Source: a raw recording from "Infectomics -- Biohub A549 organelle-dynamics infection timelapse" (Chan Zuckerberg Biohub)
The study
Live A549 human lung adenocarcinoma cells carrying a fluorescent organelle reporter were imaged over time on Mantis, a label-free and light-sheet fluorescence microscope, uninfected or infected with Zika or dengue virus. With this marker there are 12 uninfected, 6 Zika and 12 dengue fields.

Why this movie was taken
It is one dengue field (MOI 5, well C4) of a collection made to follow organelle markers during infection; it was not chosen for what it shows. Top panel: fluorescence, green = G3BP1 (cytosolic; gathers in stress granules), magenta = mCherry viral infection sensor. From general knowledge, not the record, such sensors are anchored in the endoplasmic reticulum and move into the nucleus once the viral protease cuts them. Bottom panel: label-free phase of the same field, one plane. 44 frames, 27.6 min apart, 4 to 23.8 h after infection (taking the archive's 'hours post perturbation' as the first frame); 0.183 µm per pixel. Frame 40 is empty in the archive and shown black. Fluorescence is a projection that may not span the cells' whole depth, at gamma 0.7 and fixed contrast; the brightest parts can saturate. Bleaching, drift and focus are uncorrected. Fields of one well may overlap.

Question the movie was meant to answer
Do the distributions of G3BP1 and the sensor, and the cells' appearance in phase, change over these hours of dengue infection, and if so when and in which cells?

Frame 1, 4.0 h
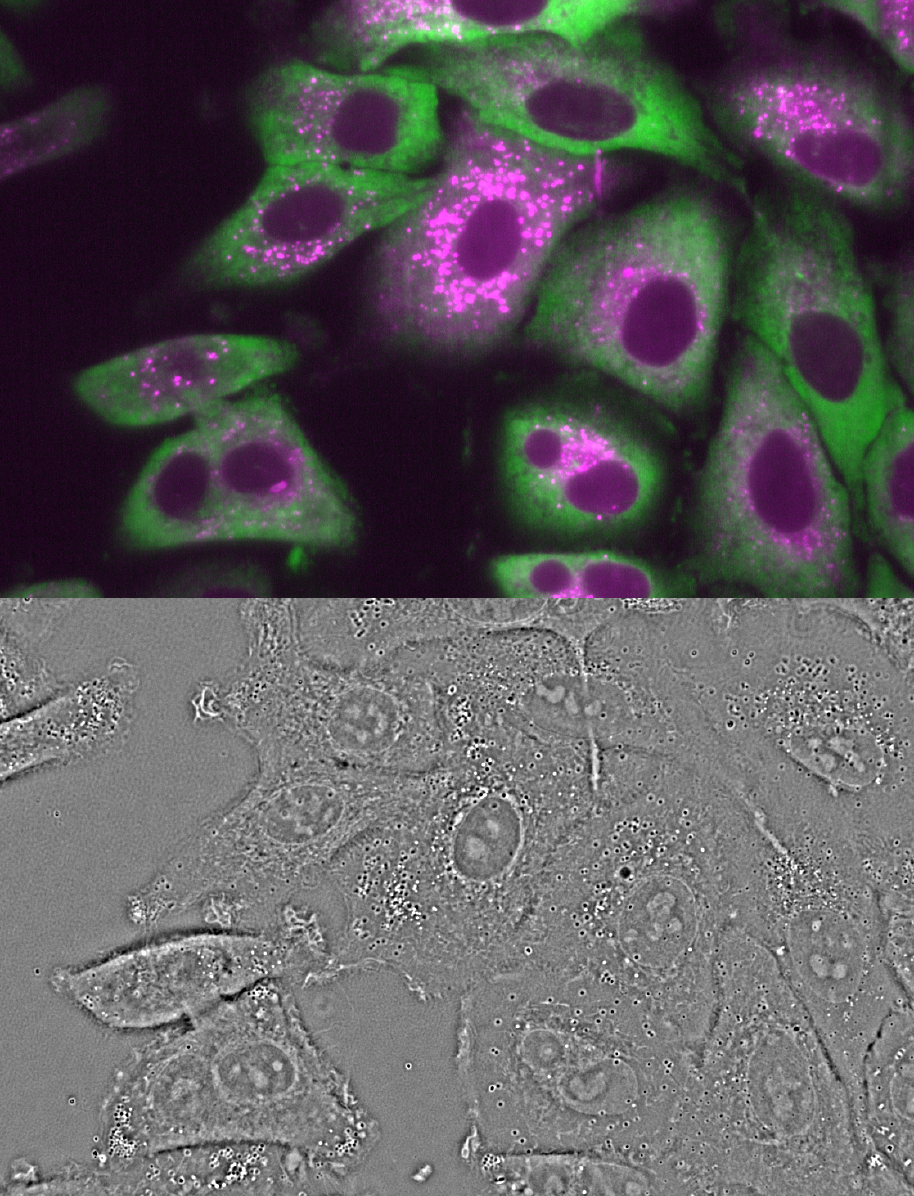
These A549 lung epithelial cells carry two readouts of dengue infection. G3BP1 is a cytosolic RNA-binding protein that condenses with stalled mRNAs into stress granules when translation initiation is blocked. The mCherry sensor should stay tethered to the ER until the viral protease NS2B-NS3, made once incoming RNA is translated there, cuts it and lets the mCherry enter the nucleus. From other work, flaviviruses replicate in remodelled ER membranes, and dengue can repress host translation while keeping stress granules rare [PMC5225315], so infection need not produce G3BP1 foci. The experiment asks which cells respond, and when.

At 4 h the cells show no clear response. G3BP1 fills the cytosol smoothly, is excluded from nuclei and forms no granules, so there is no sign of a stress-granule response. The sensor gives dim, even nuclear signal in nearly every cell, a baseline against which later accumulation must be judged, and no nucleus stands out as strongly filled. Its brightest pool is perinuclear puncta, heaviest in one central cell; these are probably lysosomes holding degradation-resistant mCherry, or sensor aggregates, rather than viral structures. One of the two cells beneath the elongated cell also has a single bright sensor body at its nuclear margin. Expression of both reporters varies between cells. In phase, the cells are mostly spread, with intact nuclei, distinct nucleoli and many small vesicles or lipid droplets; at least two are binucleate. Which cells are infected cannot yet be told.

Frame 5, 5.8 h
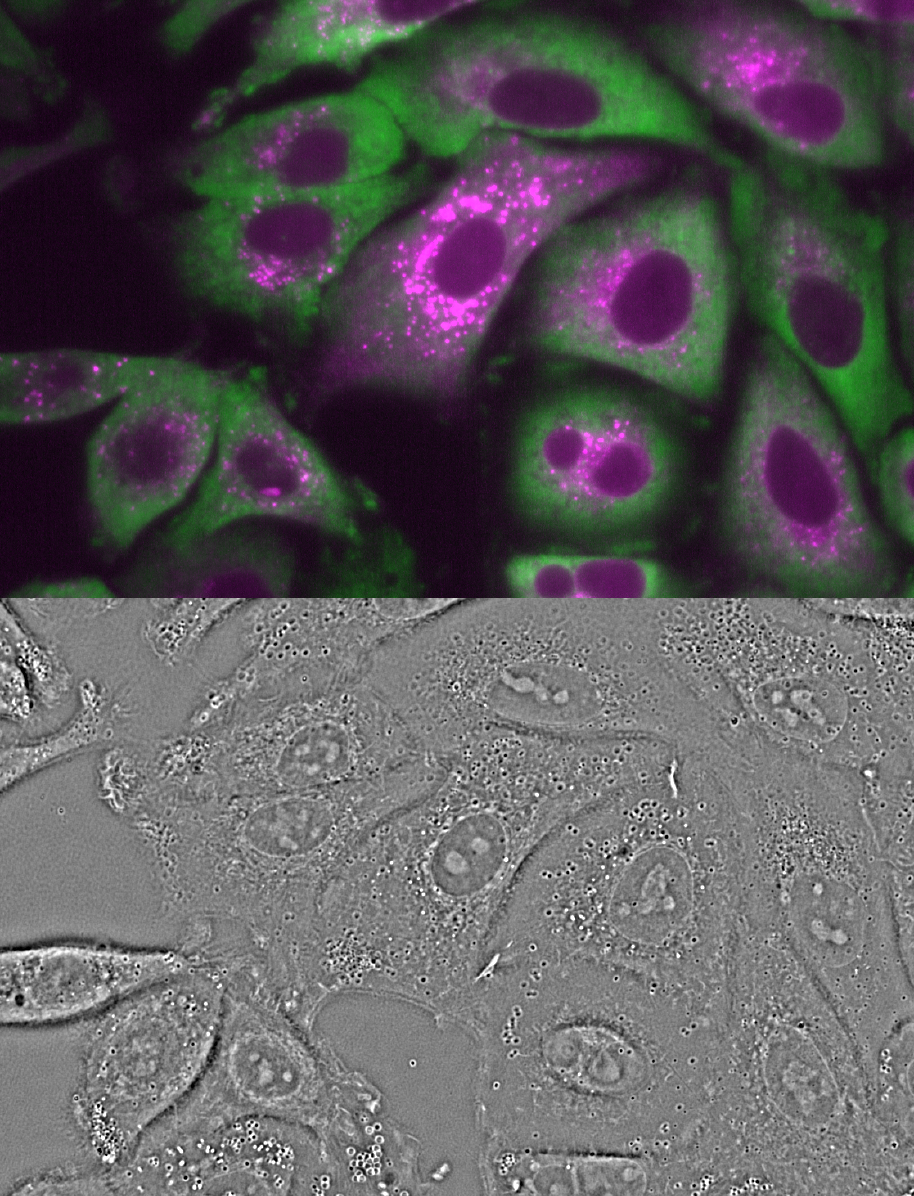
The cells are moving and reshaping, but neither reporter yet shows an infection response. G3BP1 stays smooth and granule-free, so no stress-granule response is under way. The sensor stays at its dim nuclear baseline, with no nucleus filling clearly beyond its neighbours. At this stage, protease levels may still be too low to detect, or cells may be uninfected.

The clearest change is motility. Ruffling margins push into the open space, the thick elongated cell crawls away from the group, and the central cell stretches along its long axis. The two nuclei beneath the elongated cell belong to separate cells: a cleft opens between them from 4.5 h and they draw apart. They may be recent sisters, but no division was seen. The binucleate cell, flat at 4.0 h, gathers its body from 4.5 h into an oval dome over its nuclei while its lamella stays spread, a shape change made before either reporter responds.

In the central cell, sensor puncta gather closer to the nucleus and crowd into arcs. This would fit inward lysosome transport or clustering, though the cell's reshaping could also pack them together.

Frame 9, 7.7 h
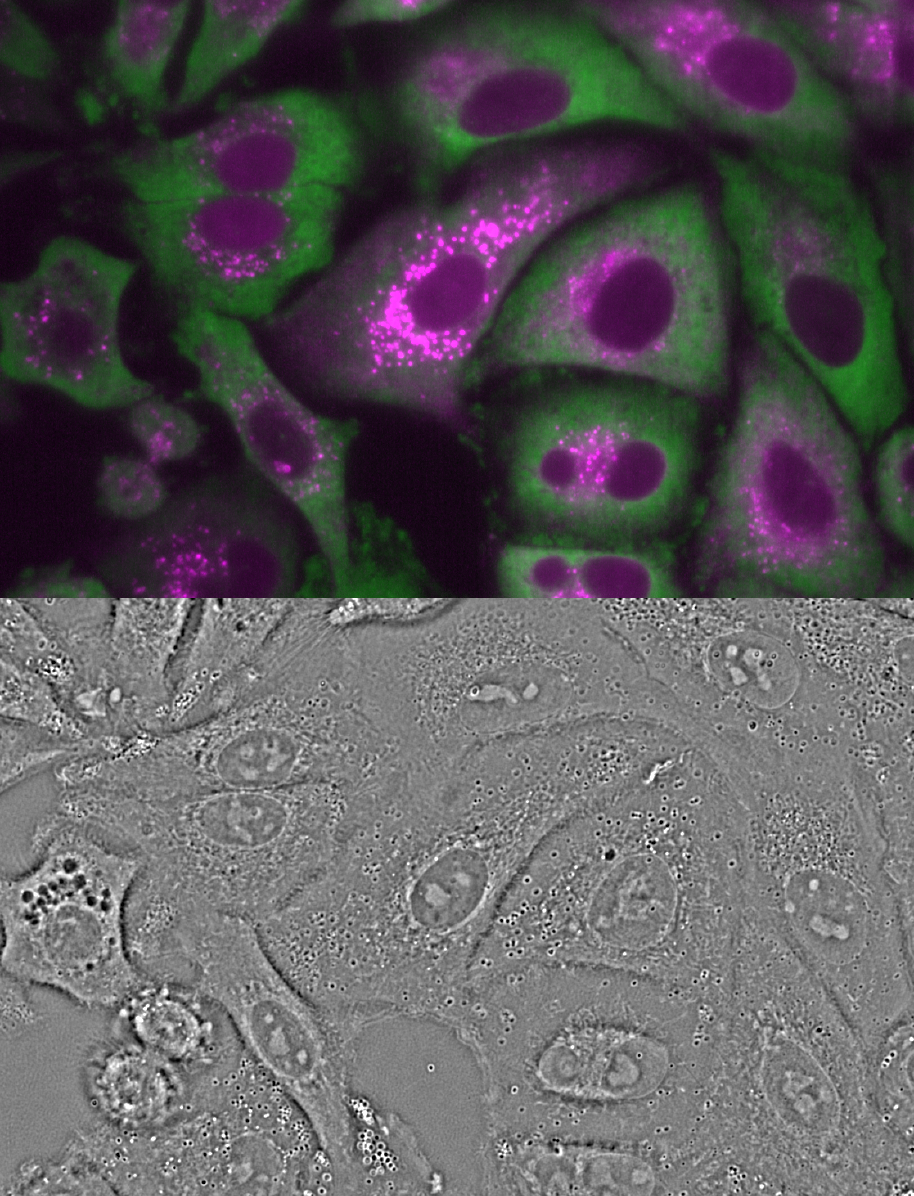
The main event is probably a division. The cell beside the elongated one detaches from its neighbour and pulls into a triangular outline at 7.2 h. By 7.7 h two small, equal, rounded bodies with blebbed edges lie side by side in its place, each with sensor puncta. Their matched size fits daughters in late cytokinesis, when cortical blebbing is common. Death by fragmentation would look similar and is not excluded; daughters should respread.

Its neighbour, the formerly elongated cell, has spread into a polygon with large phase-dark vacuoles. Nucleoli and other dense structures look bright here, so these are probably fluid-filled, perhaps macropinosomes formed during ruffling. One vacuolated cell is not evidence of infection.

In the central cell, puncta keep gathering on one side of the nucleus while others form a file along its long axis, favouring transport along microtubules over simple packing.

G3BP1 remains granule-free and no nucleus clearly fills with sensor, so infection is still undetected.

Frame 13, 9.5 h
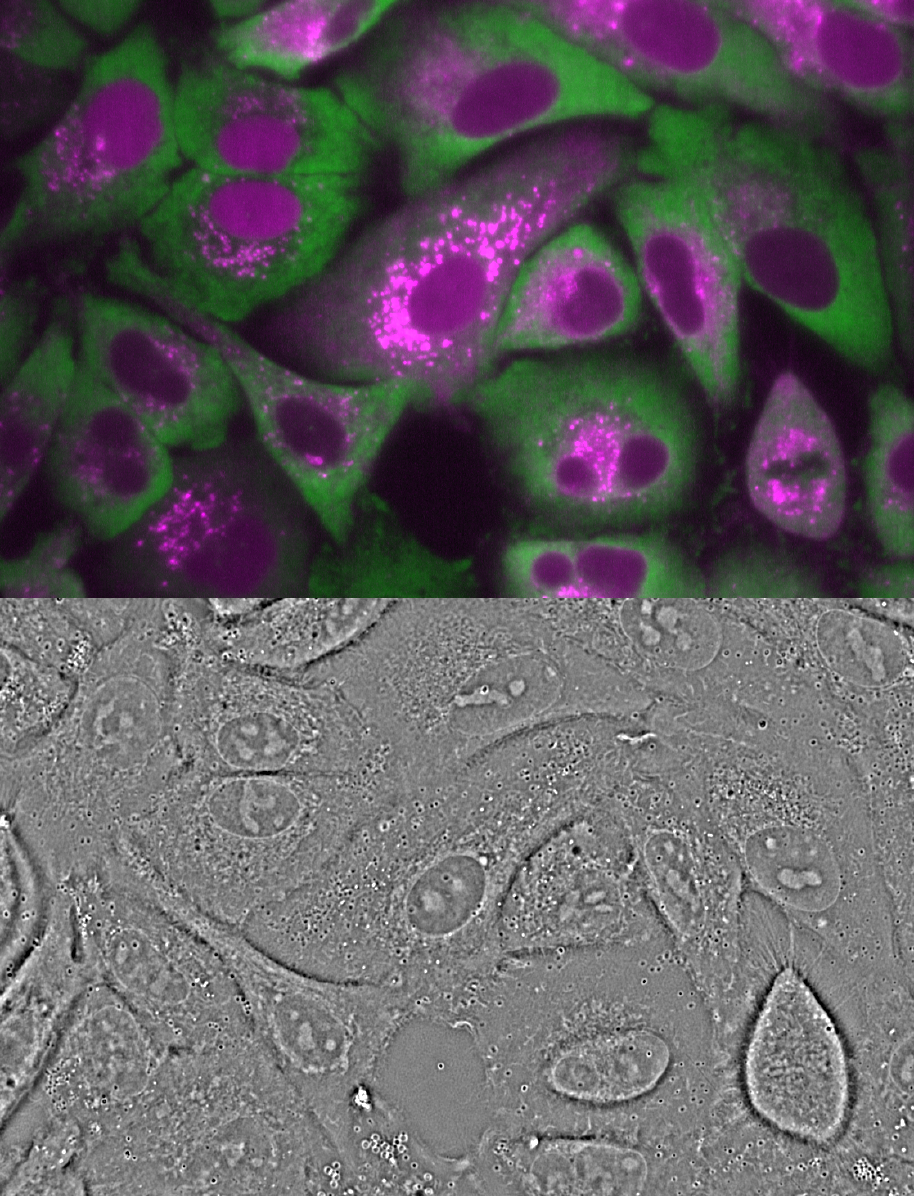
The cells are still cycling normally. The two blebbed bodies respread by 8.1 h as joined daughters with intact nuclei, which settles that event as division rather than death. Their tapered undivided neighbour, which carries the sensor body at its nuclear margin, stays beside them. The large cell next to the central one divides next: its nucleoli fade and sensor rings its nucleus at 8.1 h, it is a cleaving dumbbell at 8.6 h, and two daughters with reformed nuclei spread by 9.1 h. A third cell rounds between 9.1 and 9.5 h into metaphase, its chromosome plate excluding both reporters, puncta parted to either side and retraction fibres trailing. With the nuclear envelope gone, nuclear sensor mixes into cytoplasm, so mitotic cells cannot be scored for cleavage.

Nuclear sensor is rising. It roughly doubles in the adjoining pair between 7.7 and 9.5 h and increases modestly in the central cell and a cell near that pair, while the tapered cell and nuclei on the far side stay dim. This fits early protease cleavage: with another ER-anchored reporter, nuclear entry began about 8 h after dengue infection [PMC9640912]. Changes in nuclear height or focus could contribute, so it must keep rising to count. G3BP1 remains granule-free.

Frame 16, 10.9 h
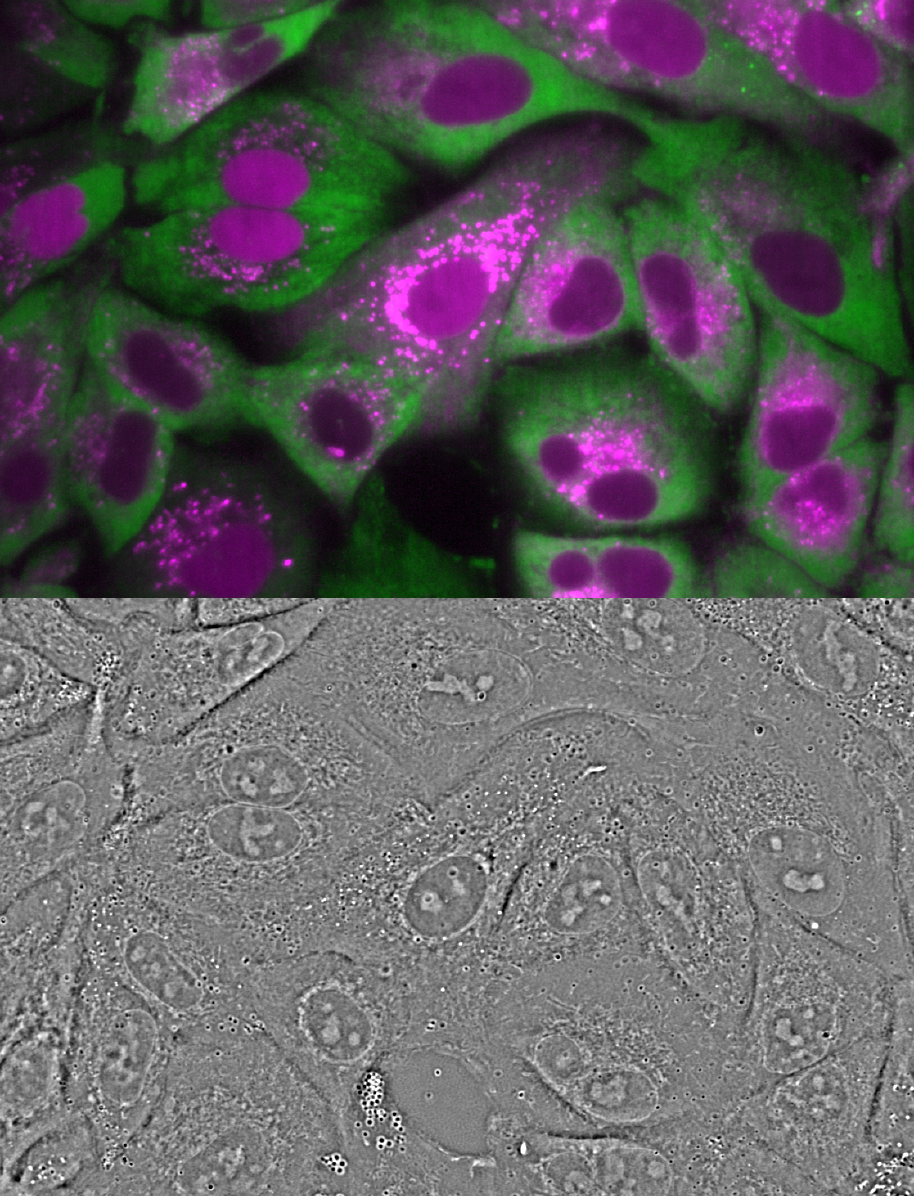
The infection readout is beginning to separate cells. Nuclear sensor rises further in the central cell and the adjoining pair, to nearly twice and more than twice their starting levels, and stays high in the neighbour beyond that pair, the same cells I flagged at 9.5 h, while several nuclei elsewhere stay near baseline. A sustained rise confined to certain cells makes early cleavage by the viral protease more likely and a field-wide focus change less so. It remains provisional, because the neighbour is also becoming more compact, which could thicken its nucleus. G3BP1 stays smooth in these cells; faint specks in one large cell at the field's edge, beyond the central cell, are the first hint of condensation.

Division still completes normally. The metaphase cell has split by 10.0 h, its daughters holding compact chromatin that excludes sensor; by 10.4 h the nuclei are re-forming and taking up sensor, and by 10.9 h the daughters have spread, with nucleoli.

The triangular cell below the central cell, the undivided neighbour of the cell that split at 7.7 h, pulls in its long tail. Its nucleus stays dark apart from the sensor body at its margin. In the binucleate cell, the two nuclei shift around a shared cluster of puncta, probably through microtubule motors acting near the centrosome.

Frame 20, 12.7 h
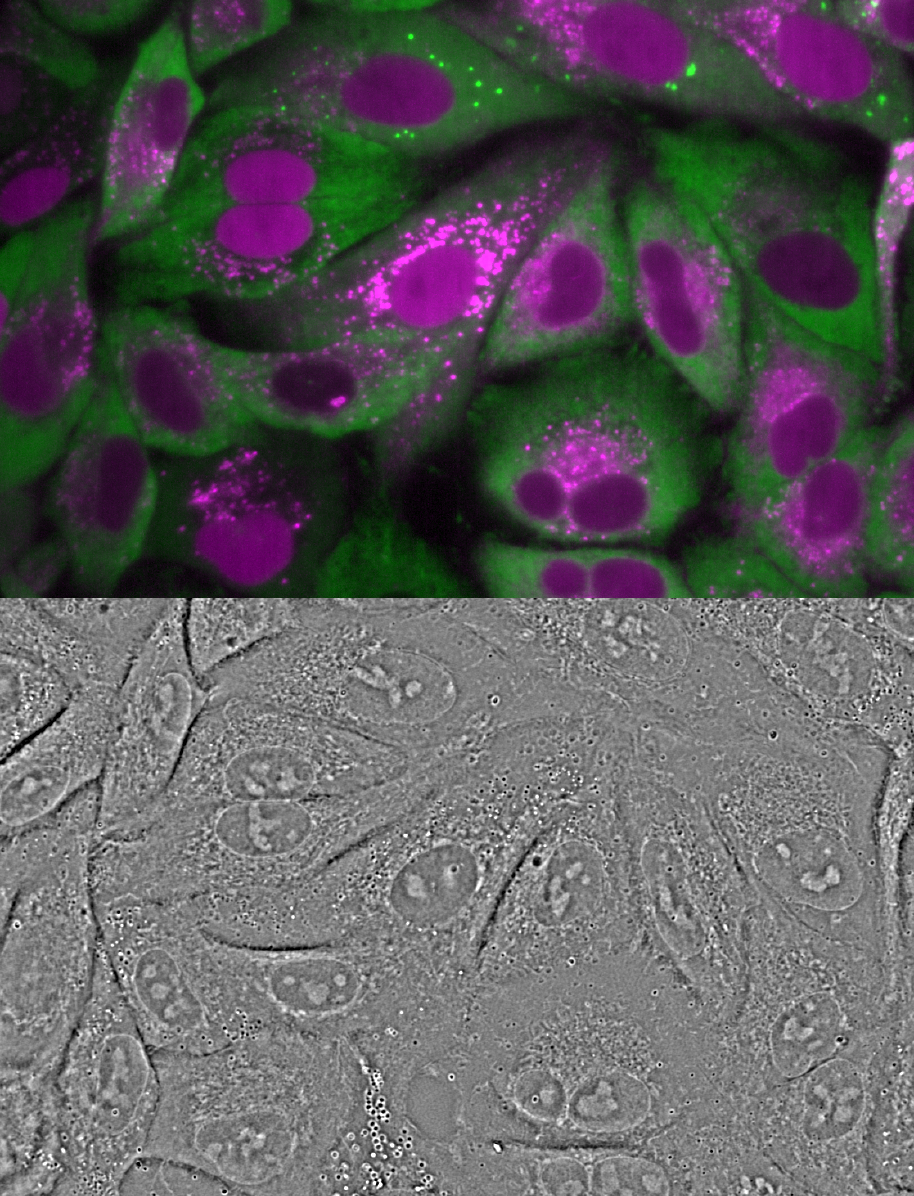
G3BP1 is now condensing into foci in a few neighbouring cells. The foci are clear by 11.4 h in a large cell at the field's edge, beyond the central cell. In the broad cell bordering the adjoining pair, about 18 appear within one frame, between 11.8 and 12.3 h, and some 15 persist at 12.7 h. A third cell at that edge also shows some.

Two kinds of body would look alike here. Viral double-stranded RNA can activate PKR, which phosphorylates eIF2α, stalls initiation and builds stress granules. It can also activate RNase L, which in A549 cells produces small, round G3BP1 bodies without needing PKR or eIF2α phosphorylation [PMC7008361]; dengue often activates RNase L in these cells [PMC8177694]. G3BP1 alone cannot separate them, so the foci need not mean that translation initiation has stalled. Because most cells stay smooth, a field-wide stress is unlikely. The foci-bearing nuclei hold moderate sensor signal, yet the central cell and pair, which are more sensor-rich, have no foci. The two readouts therefore do not coincide, as variable timing or viral suppression of granules would allow.

The triangular cell finally retracts its tail after 12.3 h. The binucleate cell's dome has flattened by 11.4 h, so that contraction was reversible.

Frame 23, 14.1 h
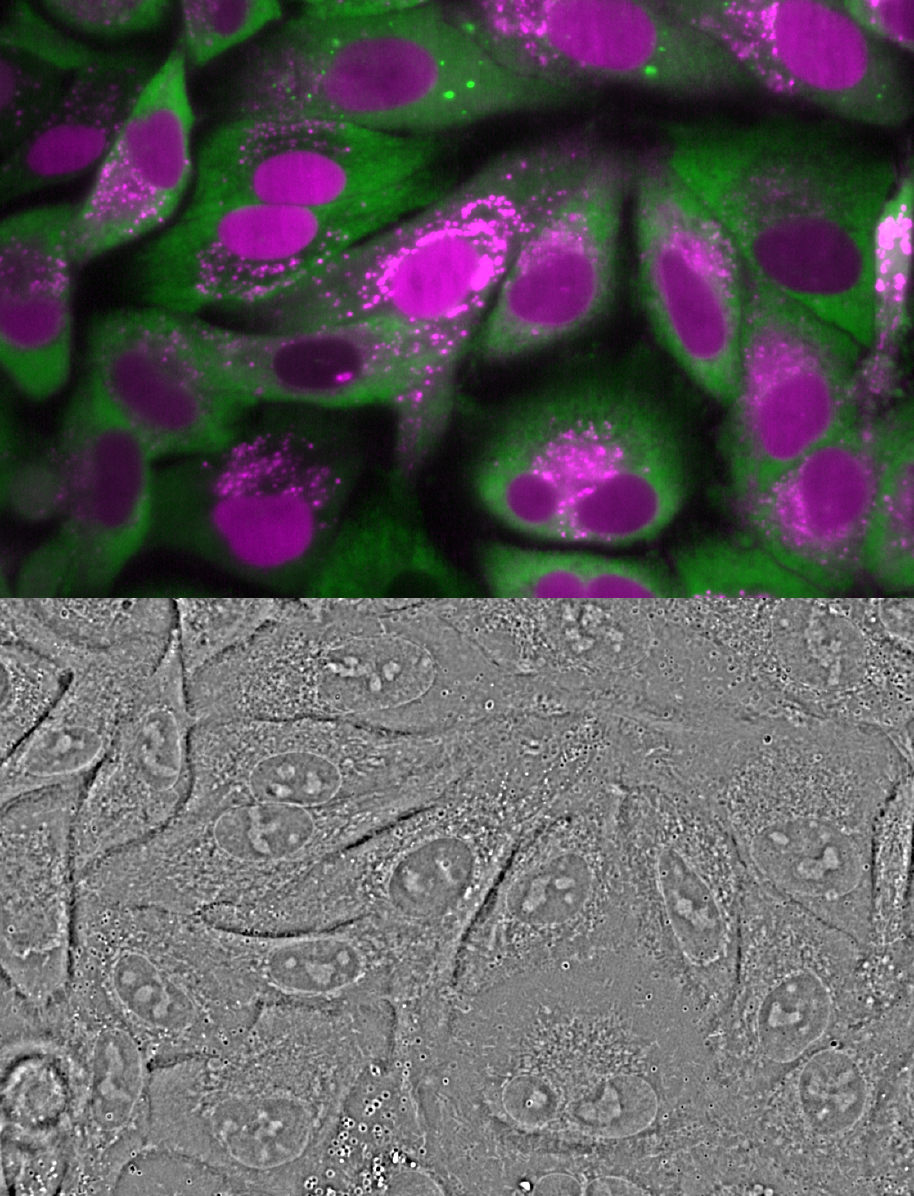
The sensor pattern sharpens while the G3BP1 foci persist. Nuclear sensor climbs steeply after 13.2 h in the central cell and pair, which now far exceed the dark nucleus of the triangular cell. Thin lamellae darken in fluorescence while phase shows them still spread, so the imaged depth has probably shifted away from flat cytoplasm. That shift could brighten nuclei, but it does not explain why the triangular cell's nucleus stays flat. This favours continuing protease cleavage in the central cell and pair, still without clear foci there.

The broad cell bordering the pair still holds about 15 foci at 14.1 h, as at 12.7 h, but fewer of them are large. The bodies may be losing material, or the depth shift may be hiding some of them; a collapse of the response is not shown.

Sensor puncta in the central cell clump into a tight perinuclear arc by 14.1 h; in the binucleate cell they fill the gap between its nuclei. One cell rounds up at the field's edge by 13.2 h and stays round, so mitosis or death is unresolved. Phase shows no widespread cell damage.

